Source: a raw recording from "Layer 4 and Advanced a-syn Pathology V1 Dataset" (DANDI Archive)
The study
Alpha-synuclein preformed fibrils, which seed Lewy-like aggregates, were injected into mouse primary visual cortex (V1), and neuronal calcium was imaged there in vivo 3-6 months later in layer 4 mice, and at 11-13 months in another line.

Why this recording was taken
It is one of many runs collected to follow V1 activity, and was not chosen for what it shows. Live Scnn1a-Cre:GCaMP8s mouse 1305, 6 months after injection, spontaneous run (no visual stimulus is listed). The file does not say whether this mouse got fibrils or was a control. GCaMP8s, mainly in layer 4 excitatory neurons, brightens when they fire; it does not label aggregates. Left: two-photon fluorescence, fixed contrast. Right: dF/F of the same field against each pixel's 30th percentile in this clip, 0% (black) to +133% (white); fine speckle is noise, embossed edges are tissue motion. Raw rate 10 Hz; 4 raw frames averaged per movie frame (0.4 s), so faster events are blurred. The clip is 150 frames, 0-59.6 s, raw frames 1181-1780 of 3000. Rigidly aligned and smoothed; no bleaching correction. Scale not recorded; the view may be rotated or mirrored.

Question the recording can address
Which cells in this field change in fluorescence without a listed stimulus, when, and how are any changes distributed in space and time?

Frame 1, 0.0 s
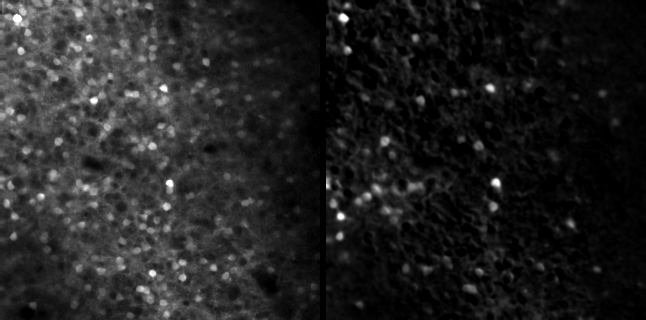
The plane is a sheet of V1 in a living mouse, where GCaMP8s sits mainly in layer 4 excitatory neurons, whose small round somata crowd a diffusely labelled neuropil of dendrites and axons. The larger dark gaps are probably blood vessels, and the smaller ones unlabelled cells. Layer 4 normally receives visual thalamic input, amplifies it through recurrent excitation and passes it largely to layer 2/3. When a neuron fires, calcium enters through voltage-gated channels and the sensor brightens, fading over several hundred milliseconds or more. With no listed stimulus, firing would reflect ongoing thalamic and cortical drive, and probably arousal. Fibril-seeded alpha-synuclein could disturb such activity, but this mouse's treatment is unknown and aggregates are not labelled.

At this moment activity is sparse: a few dozen scattered somata stand above their own baselines, a few strongly, while most stay near rest. Several moderately active cells form a loose cluster with raised signal between them, perhaps from shared input or local neuropil, though one frame cannot show coordination. Many somata bright in raw fluorescence show little dF/F, so their brightness probably reflects expression or resting calcium rather than current firing. The dim flank of the field gives weak signal, so quiet there is not proof of silence.

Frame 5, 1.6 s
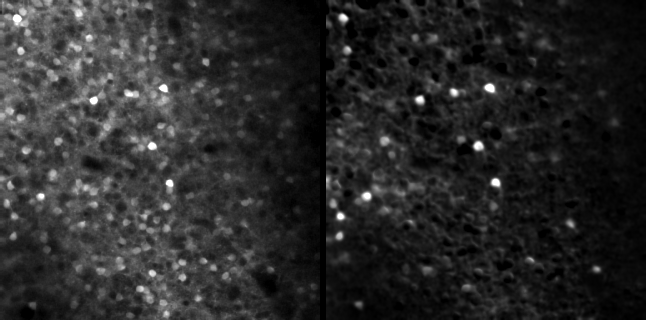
Activity builds in individual neurons, several of which step up at the same moments. In the upper-middle field, one already active soma and two neighbours all brighten at 0.4 s. One of those neighbours jumps again at 1.2 s, together with a fourth cell nearer the centre that had been flat until 0.8 s and is still climbing at 1.6 s. Stepwise rises fit successive bursts of spikes that add calcium faster than it is cleared. The shared steps point to common input, although so few coincident cells could be chance.

Other cells are already declining: one soma peaks near 0.4 s and then fades, as expected when firing slows and calcium is extruded or buffered. The loose cluster also separates, with one member strengthening while most of the others and the signal between them weaken, so its cells are not locked together.

By 1.2–1.6 s the neuropil rises modestly over much of the field, leaving quiet somata as dark discs. This probably reflects more widespread dendritic and axonal activity, with edges sharpened by a small displacement of the tissue.

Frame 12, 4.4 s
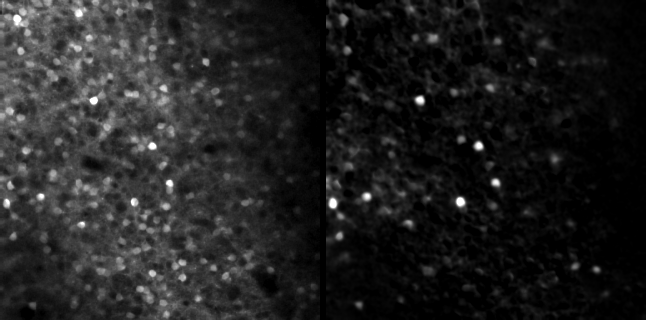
Firing keeps turning over among individual neurons while background activity subsides. Two somata switch on late and far apart: one in the centre is flat at 3.6 s, already strong at 4.0 s and among the brightest by 4.4 s, and one at the field's edge climbs from a modest level over the same frames. Their near-coincident onset could be shared drive or chance. Two neighbours in the lower part of the dim flank brighten together by 3.2 s and then fade, and another cell rises and falls within about 2 s, fitting brief bursts.

The cells of the earlier upper-middle group part ways. The last to rise, nearer the centre, stays close to its maximum until about 4.0 s and one of the others also stays bright, which suggests repeated spiking, since a single burst should have faded. The other two decline, one losing more than half its signal within 1.6 s of its peak, as expected when firing slows and sensor and calcium decay take over.

The neuropil falls across the field by 4.4 s, just as the two late cells peak, so these bursts need not accompany a population-wide rise.

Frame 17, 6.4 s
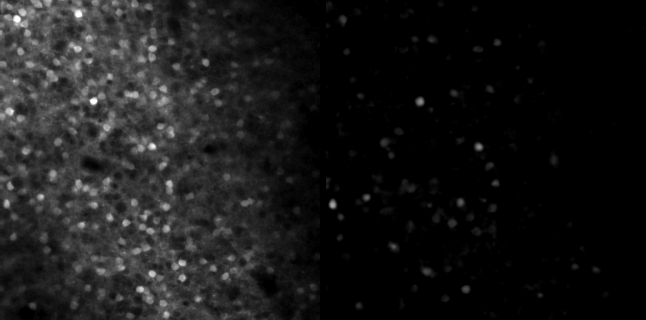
The active layer 4 neurons wind down together into a quieter state. The centre cell that had just switched on stays at its peak to 4.8 s and loses most of its signal by 6.4 s, while the edge cell holds until about 5.2 s and then declines. The two persistently bright cells of the upper-middle group also dim from about 5.2 s. Many cells take their largest drop in the same frame, 5.6 s, as the neuropil falls, so shared drive has probably waned, leaving calcium clearance and sensor decay to dominate. Remaining signal need not mean ongoing spikes.

The neuropil rebounds at 4.8–5.2 s, so its earlier fall was brief, then subsides almost to baseline by 6.4 s. A small tissue displacement settles over these frames and removes embossed edges, but it is too slight to account for the loss of signal in whole somata.

Quieting is not silence. One lower soma brightens at 4.8 s and fades, a nearby one is raised from 5.2 to 6.0 s, and several central-lower somata become modestly active by 6.0–6.4 s. Local bursts therefore continue while the background falls.

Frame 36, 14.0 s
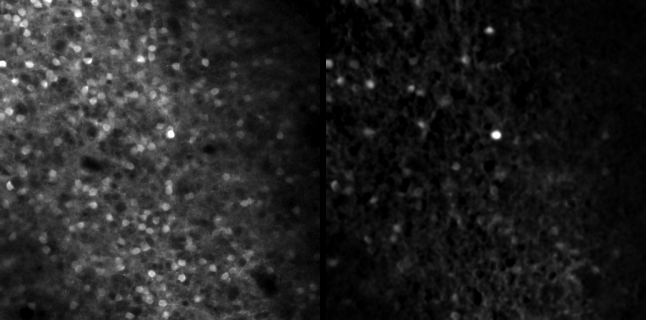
The layer 4 population reaches its deepest lull so far, then many scattered neurons switch on at nearly the same moment. At 6.8–7.2 s the neuropil and almost every soma are at or below baseline. Against that quiet, the same centre neuron that burst at 4.0 s fires again: it rises sharply at 8.0 s, peaks at 8.4 s and is mostly faded by 10.4 s.

At 9.6 s about a dozen somata across the field step up in a single frame, more than independent timing would be expected to give, as the neuropil rises briefly, most in the lower field. This fits a short shared drive reaching selected cells. Several upper-field neurons recruited then stay bright through 12.8 s, longer than one brief burst would predict, so they probably keep firing.

A neuron near the centre, faint at 7.6–8.8 s, steps up at 9.6 s and again at 11.6–12.0 s, when another brief lower-field rise occurs. It is the brightest cell by 14.0 s, probably because repeated firing adds calcium faster than it is cleared. From 13.2 s a broader, longer neuropil rise leaves quiet somata dark, which probably reflects renewed distributed synaptic and axonal activity, perhaps with arousal.

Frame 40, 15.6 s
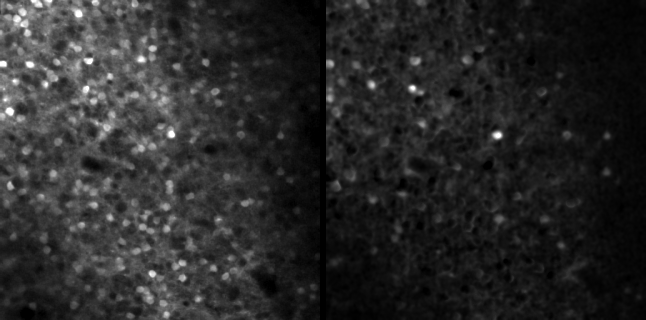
A broad neuropil rise returns at 15.6 s, after the earlier one recedes and leaves the upper field near baseline at 14.4 s. The return is strongest in the upper and middle field and leaves quiet somata and a probable vessel dark. It could reflect renewed distributed synaptic and axonal activity, but rims along cells and the vessel suggest that tissue shift contributes to this one-frame jump.

Individual neurons keep their own timing beneath it. The central neuron stays brightest throughout, so it has probably kept firing, because one brief burst should have faded. In an adjacent upper-field pair, one soma weakens until 15.2 s and then brightens sharply by 15.6 s, while its partner stays modest, as a new burst in one cell would predict. Another soma nearby is faint at 14.4 s and climbs from 14.8 s, before the background jump. The active neuron near the upper edge fades steadily, probably as firing slows and calcium clears.

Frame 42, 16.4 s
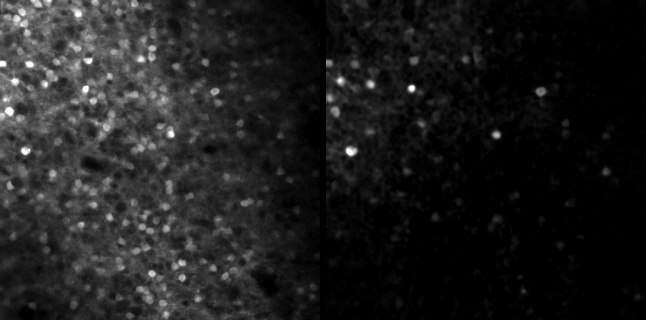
Two distant layer 4 neurons start new bursts while the shared background collapses, again separating single-cell firing from the neuropil. A soma on the left flank is indistinct at 15.6 s, bright by 16.0 s and among the strongest at 16.4 s. Another in the right upper field climbs from a faint rim over the same frames. Both first appear as rings or crescents, probably because GCaMP is largely kept out of the nucleus and reports calcium in the surrounding cytoplasm. A third soma near the left edge joins by 16.4 s. Shared input could link these onsets, but so could chance.

The soma that brightened in the upper pair stays bright as its partner fades, while the long-active central neuron begins to dim, so its firing has probably slowed.

The neuropil drops to near baseline by 16.4 s, lingering mainly in the upper left. So patchy a fall, with the tissue steady and its cells still sharp, fits waning distributed input better than a change of focus. GCaMP8s can follow it, since its signal halves in about 0.2 s in fly neurons (PMC10060165).

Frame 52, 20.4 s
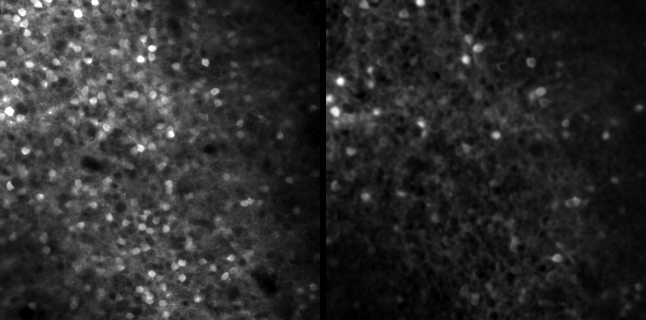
The layer 4 network drops into another deep lull, almost as quiet as the one near 7 s, then shared activity rebuilds in two steps. At 17.2 s the neuropil is at or below baseline almost everywhere, leaving only about a dozen clearly active somata. It returns within 0.8 s, by 18.0 s, as several scattered somata brighten with it, holds, and rises again at 20.4 s with a second group of onsets. This sustained recovery, with cells recruited at its steps and the tissue steady, fits renewed synaptic and axonal drive.

The active cells turn over across the lull. The soma that lit up on the left flank decays to less than half by 17.6–18.0 s, then brightens again at 18.4–18.8 s, so it probably fires a second, smaller burst. The bright upper-middle soma is nearly gone by 19.2 s, as expected when bursts end and calcium clears. One left-edge cell recovers strongly by 18.0 s, while another below it climbs through 20.4 s along with its surrounding neuropil, perhaps from local recurrent input. An upper-field cell brightens by 18.4 s, and its neighbour joins only by 20.4 s. The long-active central neuron persists throughout, so its earlier dimming did not mark an end to its activity.

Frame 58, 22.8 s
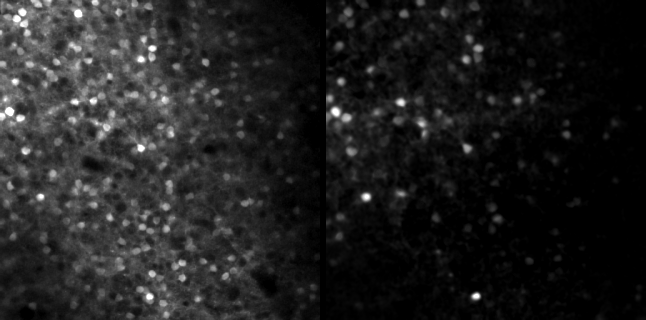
Shared activity reaches its strongest and longest level so far, from 20.4 to 22.0 s, and recruits new layer 4 neurons before draining away. As it steps up, three somata begin within 0.4 s of each other: a lower soma and a triangular soma near the centre brighten from 20.4 s and an upper-left soma from 20.8 s, and all remain bright. Their near-coincident onset with the neuropil rise suggests common drive, while signals that stay high for more than a second probably reflect continued spiking. A neuron low on the left flank, different from the one that burst at 16 s, keeps its own timing and surges at 22.0–22.4 s.

Other cells end their bursts: a right upper pair peaks near 20.8–21.2 s and has faded to about half or less by 22.0 s, as firing slows and calcium clears.

Near the left edge, one soma beside the bright edge cell strengthens from 21.6 to 22.4 s and stands out as the surrounding neuropil recedes. The wider background falls from 22.4 s and is low by 22.8 s, while most active somata stay bright. Single-cell firing therefore outlasts the shared drive that probably helped start it.

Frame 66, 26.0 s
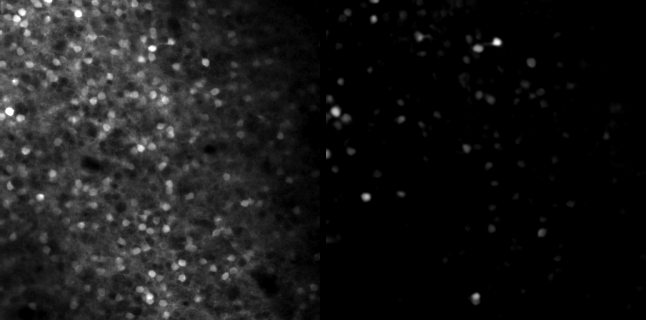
Two upper-field neurons begin bursts strong enough to reveal their neurites. One is distinct by 24.0 s, among the brightest cells by 24.4 s and still bright at 26.0 s. A thin process runs from it toward a neighbouring soma and appears while that soma is still modest, so it probably belongs to the bursting cell, whose repeated spiking raises calcium in a dendrite or axon as well as the soma. The neighbour, already moderately active at 22–23 s, dips at 24.4 s and brightens again by 25.6 s; contact between them is unproven. The second neuron appears by 25.6 s with branching processes, probably dendrites invaded by back-propagating spikes, and has already dimmed at 26.0 s.

Left of centre, the earlier bright upper-left soma fades while an adjacent cell rises to its peak at 24.0 s. The triangular cell holds near its level until about 25 s. The lower burst cell stays bright until 25.6 s, and a soma touching it emerges.

Neuropil falls below baseline at 23.2 s, returns by 24.0 s, more strongly in the centre and right than on the left, and collapses again by 26.0 s. The somata keep their sharpness and contrast through both falls, so waning distributed input explains them better than lost focus or light.

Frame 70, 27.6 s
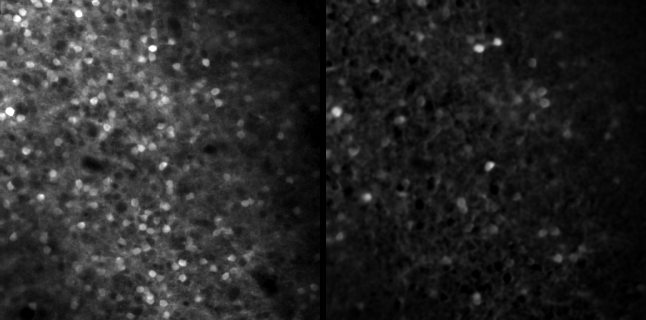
Bursts wind down at different rates through a lull, and shared activity then rebuilds. In the bright upper-field pair, the soma with the neurite loses about half its signal from 26.0 to 26.8 s while its neighbour stays nearly level, so the neighbour becomes marginally the brighter. The connecting process fades along with the first soma, so it probably belongs to that cell. Both somata brighten again by 27.6 s. This is not a clean handover; common input or a connection could link their later rise, but the movie does not show which.

A soma near the centre is faint at 26.0 s, climbs at each step and is among the brightest by 27.2–27.6 s, probably through repeated spikes. Its rise begins while the neuropil is still near baseline, so it did not need the wider rise to start. The lower burst cell and the left-flank cell wane as calcium clears.

Neuropil returns faintly at 27.2 s and spreads across the field by 27.6 s, as several right-side somata also brighten. Renewed shared drive could explain both; a small lateral tissue shift at 27.6 s accounts for the dark rims.

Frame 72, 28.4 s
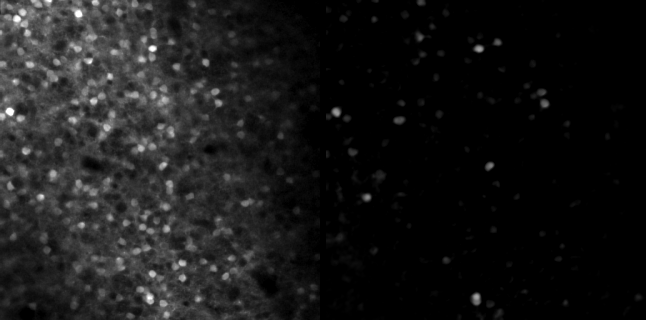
Two layer 4 neurons fire new bursts as the background signal collapses, so their onsets do not follow the wider rise. A lower soma, modest at 27.6 s, is among the brightest by 28.0 s and holds through 28.4 s, probably with continued spiking. One member of the right upper pair also jumps at 28.0 s while its partner changes less, then slips back. Their shared timing could be common input or chance, as they lie far apart.

The neuropil thins at 28.0 s and falls below its baseline across the field by 28.4 s. Quiet somata keep their contrast against the dimmer surroundings, so the calcium signal of the neuropil itself has probably fallen as distributed input wanes. Several right-side somata that had brightened at 27.6 s dim with it, which is what brief recruitment by that input would give, although neuropil light overlapping the somata may add to their apparent loss.

The left-edge, centre and left-flank cells stay clearly active, so their calcium elevation is their own rather than borrowed from surrounding neuropil.

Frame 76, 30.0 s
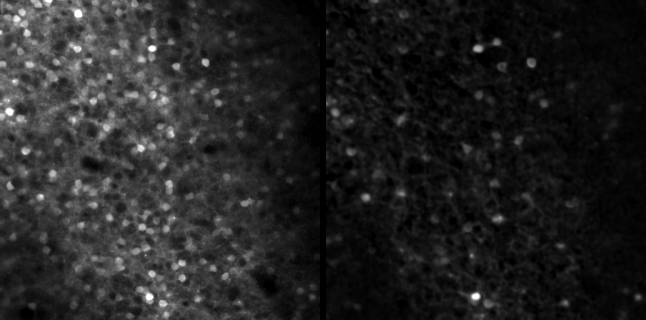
A new set of layer 4 neurons takes over as the shared background rebuilds from another lull. The centre cell that was bright at 28.4 s fades into its surroundings by 30.0 s, and the left-edge cell also weakens. Falling somatic signal while neuropil rises fits slowed firing and calcium clearance.

A right upper soma becomes distinct by 29.2 s and strengthens to 30.0 s. It begins before the neuropil rises, so the wider rise did not start it. A lower-central soma instead appears at 29.6 s and jumps at 30.0 s, and the triangular cell re-emerges alongside it, perhaps recruited by shared drive. The lower burst cell dims, then brightens again, probably with renewed spiking, and the left-flank cell stays active.

The process between the bright upper pair is visible again at 29.6 s, when both somata strengthen together, consistent with spikes reloading the neurite of the cell it belongs to. Neuropil flickers at 28.8 s, then rises from 29.6 s with several of these onsets, which fits returning input; dark rims show that a slight tissue shift adds to its texture.

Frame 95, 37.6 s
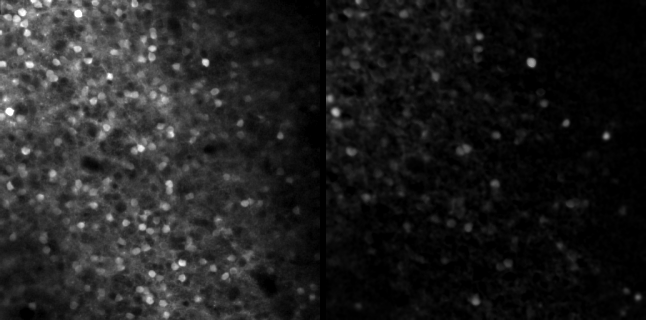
Several layer 4 neurons fire strongly under the weak, fluctuating background. The right upper soma that was strengthening at 30.0 s is very bright by 32.4–33.6 s and still raised at 37.6 s. A signal held this long probably reflects repeated spiking, with slower firing and calcium clearance in its decline. The centre neuron that burst at 4 and 8 s fires again at 33.6 s and has nearly gone by 35.2 s, a brief burst like its earlier ones.

Somata on or near the dim flank become active in turn: the outermost from 32.0 s, peaking near 33.2 s, then two others together at 34.8 s before fading. This shows the flank is not silent. The left-edge pair strengthens over 34.0–35.2 s, lower cell first, and an upper-field neuron reveals a thin process from 34.4 s, probably a dendrite loaded by spikes; the process fades before its soma. So many onsets within about 1 s could reflect common input, but could be chance.

The process between the upper pair is lost as the dimmer partner decays, while the other soma rises to its peak near 33.2 s, so the process most likely belongs to the dimmer cell. By 37.6 s neuropil is low except in the upper left.

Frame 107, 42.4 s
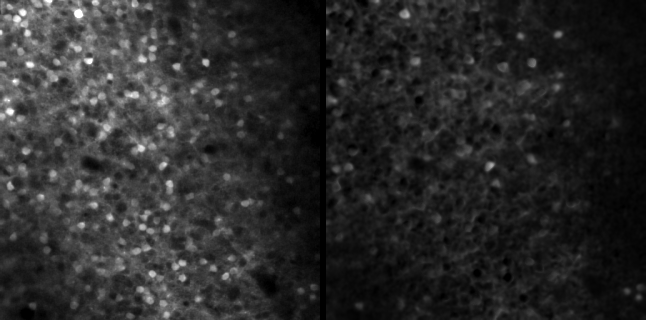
Layer 4 neurons keep handing over firing as the shared background rises, falls into a lull and rises again. A central soma that was modest at 38.4 s stays moderately active through the lull and climbs from 42.0 s to become one of the brightest by 42.4 s. An upper-field cell strengthens by 40.8 s and stays raised, probably through repeated spiking. The right upper soma dims to 39.2 s, rebounds modestly by 40.0 s and then holds near half its earlier level, so it probably still fires now and then.

Other bursts are brief. One soma flares at 38.4 s and is faint by 39.2 s; another peaks at 40.0 s and nearly vanishes by 41.6 s, fitting a few spikes followed by calcium clearance. The left-edge cell and the dim-flank pair wind down over seconds, while a neuron with a thin process fades together with that process by 39.2 s.

Neuropil peaks at 39.6 s, drops below baseline nearly everywhere by 40.4–40.8 s and rises broadly by 42.4 s, leaving quiet somata dark. Somata stay sharp and steady through the rise, so returning distributed input is the likelier cause. The sustained cells were active beforehand.

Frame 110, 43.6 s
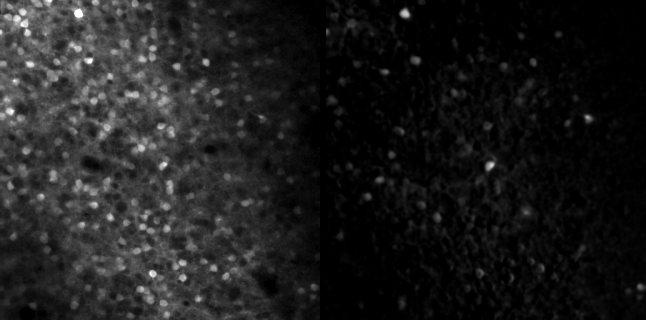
Layer 4 neurons keep firing through another collapse of the shared background, and new cells join as it falls. The central soma that climbed late in the last interval is the brightest in its neighbourhood at 43.6 s, and the upper-edge cell also strengthens. Their signals rise while the surrounding neuropil falls, so borrowed background cannot explain them; continued spiking probably does.

An upper-left soma begins to rise by 42.4 s, peaks near 43.2 s and has lost almost half its signal by 43.6 s, fitting a short burst. A dim-flank neuron emerges at 43.2 s and is bright by 43.6 s, while a compact spot with a diffuse halo below the centre may be a soma or dendrite just off the plane. The two right upper cells fade, probably as firing slows and calcium clears.

Neuropil stays raised to 42.8 s, then drops almost to baseline by 43.6 s. The tissue is displaced from 42.8 s, after the preceding rise had already peaked, so movement does not explain that rise. It does make several modest, crescent-edged somata that appear here uncertain.

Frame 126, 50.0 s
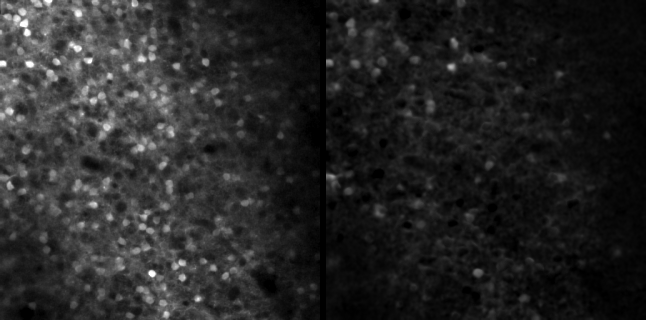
Layer 4 neurons wind down into a lull of several seconds, deepest near 46.4 s, then a different set becomes active before shared activity returns. The central soma stays strong at 44.8 s but is faint by 46.8 s, and the upper-edge and dim-flank cells fade, fitting slowed firing and calcium clearance. Two upper-left cells switch on together near 44.8 s, peak at about 45.2 s and are mostly gone by 46.4 s. Their joint burst in near-baseline surroundings could be common local input or chance.

The lower soma peaks at 44.8 s with a thin process below it, probably a spike-loaded neurite. It is lost by 46.8 s and bright again at 48.8 s, so a second burst is likely, although tissue shift around 48.0 s makes its timing uncertain. Two neighbouring upper-field somata strengthen by 48.0–48.8 s and stay active, beginning in near-baseline surroundings.

By 50.0 s neuropil rises broadly, most in the upper left, where several somata also brighten. Quiet cells appear as whole dark discs without the directional edges of 48.0 s, so renewed synaptic and axonal activity is plausible here, though a focus change remains possible.

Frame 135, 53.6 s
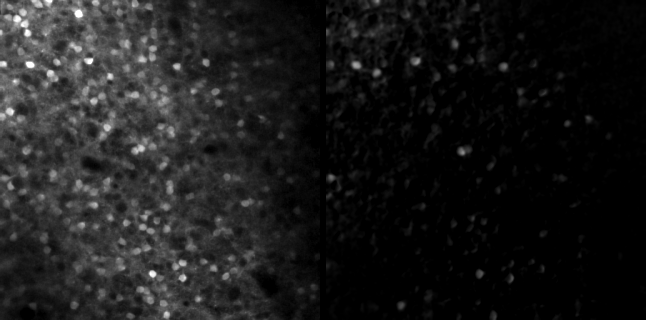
Individual layer 4 neurons fire strongly and in turn while the shared background falls away. An upper-left soma, moderate at 50.0 s, is the brightest cell by 50.8 s, holds through 52.4 s and then declines, as expected when repeated spiking slows and calcium clears. A right upper soma climbs more slowly, peaks near 51.6–52.0 s and has lost about half its signal by 53.6 s.

Near the centre, one soma appears at 50.4 s and touching neighbours join by 51.2 s. One of them surges alone at 53.2 s and stands out beside a dimmer partner at 53.6 s. Their proximity would favour shared local input, though overlapping signal could exaggerate the grouping, and the lone surge shows that they are not locked together. Two dim-flank somata become distinct by 52.8 s, while the left-edge cell with a process fades by 53.6 s.

Neuropil drains first from the lower field, is low there by 52.4 s while the upper field stays raised, flickers back at 52.8 s and collapses by 53.6 s. The uneven drain fits waning regional input. Crescent-shaped residues at 53.2–53.6 s show that the tissue jitters sideways then, so small somatic changes in those frames are uncertain.

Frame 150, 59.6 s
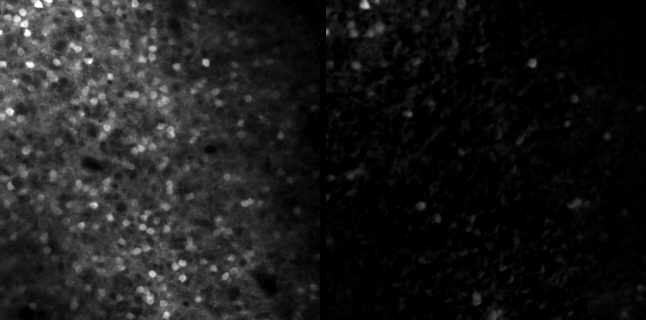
Layer 4 activity stays low for several seconds, then passes to a new set of neurons as the clip ends, with a tight upper-left group active together. Several adjacent somata there rise at 56.8–57.2 s, dip at 57.6 s yet still stand out when nearly everything else is below baseline, strengthen by 58.0–58.8 s and are already weakening at 59.6 s. A cell at the upper edge beside them starts earlier, by 55.6 s, and keeps climbing. The group's shared timing suggests common or recurrent local input, although overlapping neuropil may add to it. The right upper soma that fired strongly at 32–34 s is visible again by 56.8 s and becomes the clearest isolated cell by 59.6 s, probably through renewed spiking.

Earlier bursts end: the bright upper-left soma decays slowly and is weak by 57.6 s, and a central-lower group flickers at 55.6 s. One of the touching central cells dims, brightens alone at 58.4–58.8 s and fades again, so renewed firing is likely and the pair is not locked together.

Neuropil stays below baseline from 54.0 to 56.4 s, rises briefly at 56.8 s, falls again at 57.6 s and recovers by 58.4 s. Quiet somata keep their contrast throughout, so these swings probably track distributed synaptic and axonal activity rather than focus or light.

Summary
Layer 4 excitatory neurons in V1 receive thalamic input and amplify it through recurrent excitation. Their spikes admit calcium that GCaMP8s reports. Over this minute, firing passed among scattered neurons while a shared neuropil signal rose and fell beneath them. A few dozen somata were active at 0 s; different cells stood out by 15.6, 26.0, 42.4 and 59.6 s. Some bursts lasted about 2 s, and one centre neuron fired three of them, at 4.0, 8.0 and 33.6 s. Another central neuron rose before 14.0 s and was still active at 20.4 s, probably through repeated spiking. Strong upper-field bursts at 24–26 s revealed thin neurites, and an upper-left group became active together from 56.8–57.2 s.

Neuropil swung between about 18% below and 26% above its baseline, highest at 20.4–22.0 s and low near 7.2, 17.2, 26.0, 46.4 and 57.6 s. Quiet somata kept almost constant contrast as the field dimmed, and displacements were too small to explain the swings, so they probably reflect distributed dendritic and axonal activity, not focus or light. In other V1 recordings, in layer 2/3, neuropil is also far more coherent across the tissue than pairs of cells are (PMC5519560). More somata tended to be active when neuropil was high, although many bursts began or persisted during lulls.

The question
Largely answered. Many individual somata changed without a listed stimulus, at varied times and across most of the field, including the dim flank (32.0–35.2 s). The 26.0 s frame shows this best, with distinct active cells against a background at or below baseline. The central neuron at 15.6 s and the changed set at 42.4 and 59.6 s show turnover. Timing was partly shared: about a dozen of 138 tracked somata stepped up in one frame at 9.6 s, more than independent timing predicts, and many fell together at 5.6 s. Neighbours often still acted separately. Field-wide changes were mostly common to the whole field, but at times regional, as in the lower field at 9.6 s. Small tissue displacements (0–5, 42.8–44.4, 48 and 53 s) limit fine detail. The clip cannot establish spike counts, connections, true silence, arousal state or any effect of alpha-synuclein.

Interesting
First, a broad synchronous onset at 9.6 s followed the deep lull near 7 s and recruited cells that then fired for seconds. It could mark a brief thalamic or arousal-related drive. Confidence in the coincidence is fairly high, in its cause low. Pupil and running records aligned to such events over the full run, or thalamic axon imaging, would test this.

Second, some somata stay bright in raw fluorescence yet show little change all minute, including a lower-central cell. They may express more sensor, hold high resting calcium, or fire steadily enough to raise their own baseline. I am fairly sure of the pattern, not the cause. A calcium-independent reference fluorophore, lifetime imaging, and post hoc phospho-synuclein staining of the same cells could separate these.

Third, the upper-left group's shared activity (from 56.8–57.2 s) could mark a local recurrent or commonly driven ensemble. Confidence is low, because it is one episode with overlapping neuropil. Testing whether it recurs in the full run after neuropil subtraction, with visual tuning, would help. The upper-field pair at 24.0–27.6 s is weaker evidence for a link: the process between them probably belongs to one cell, and the other was already active beforehand.

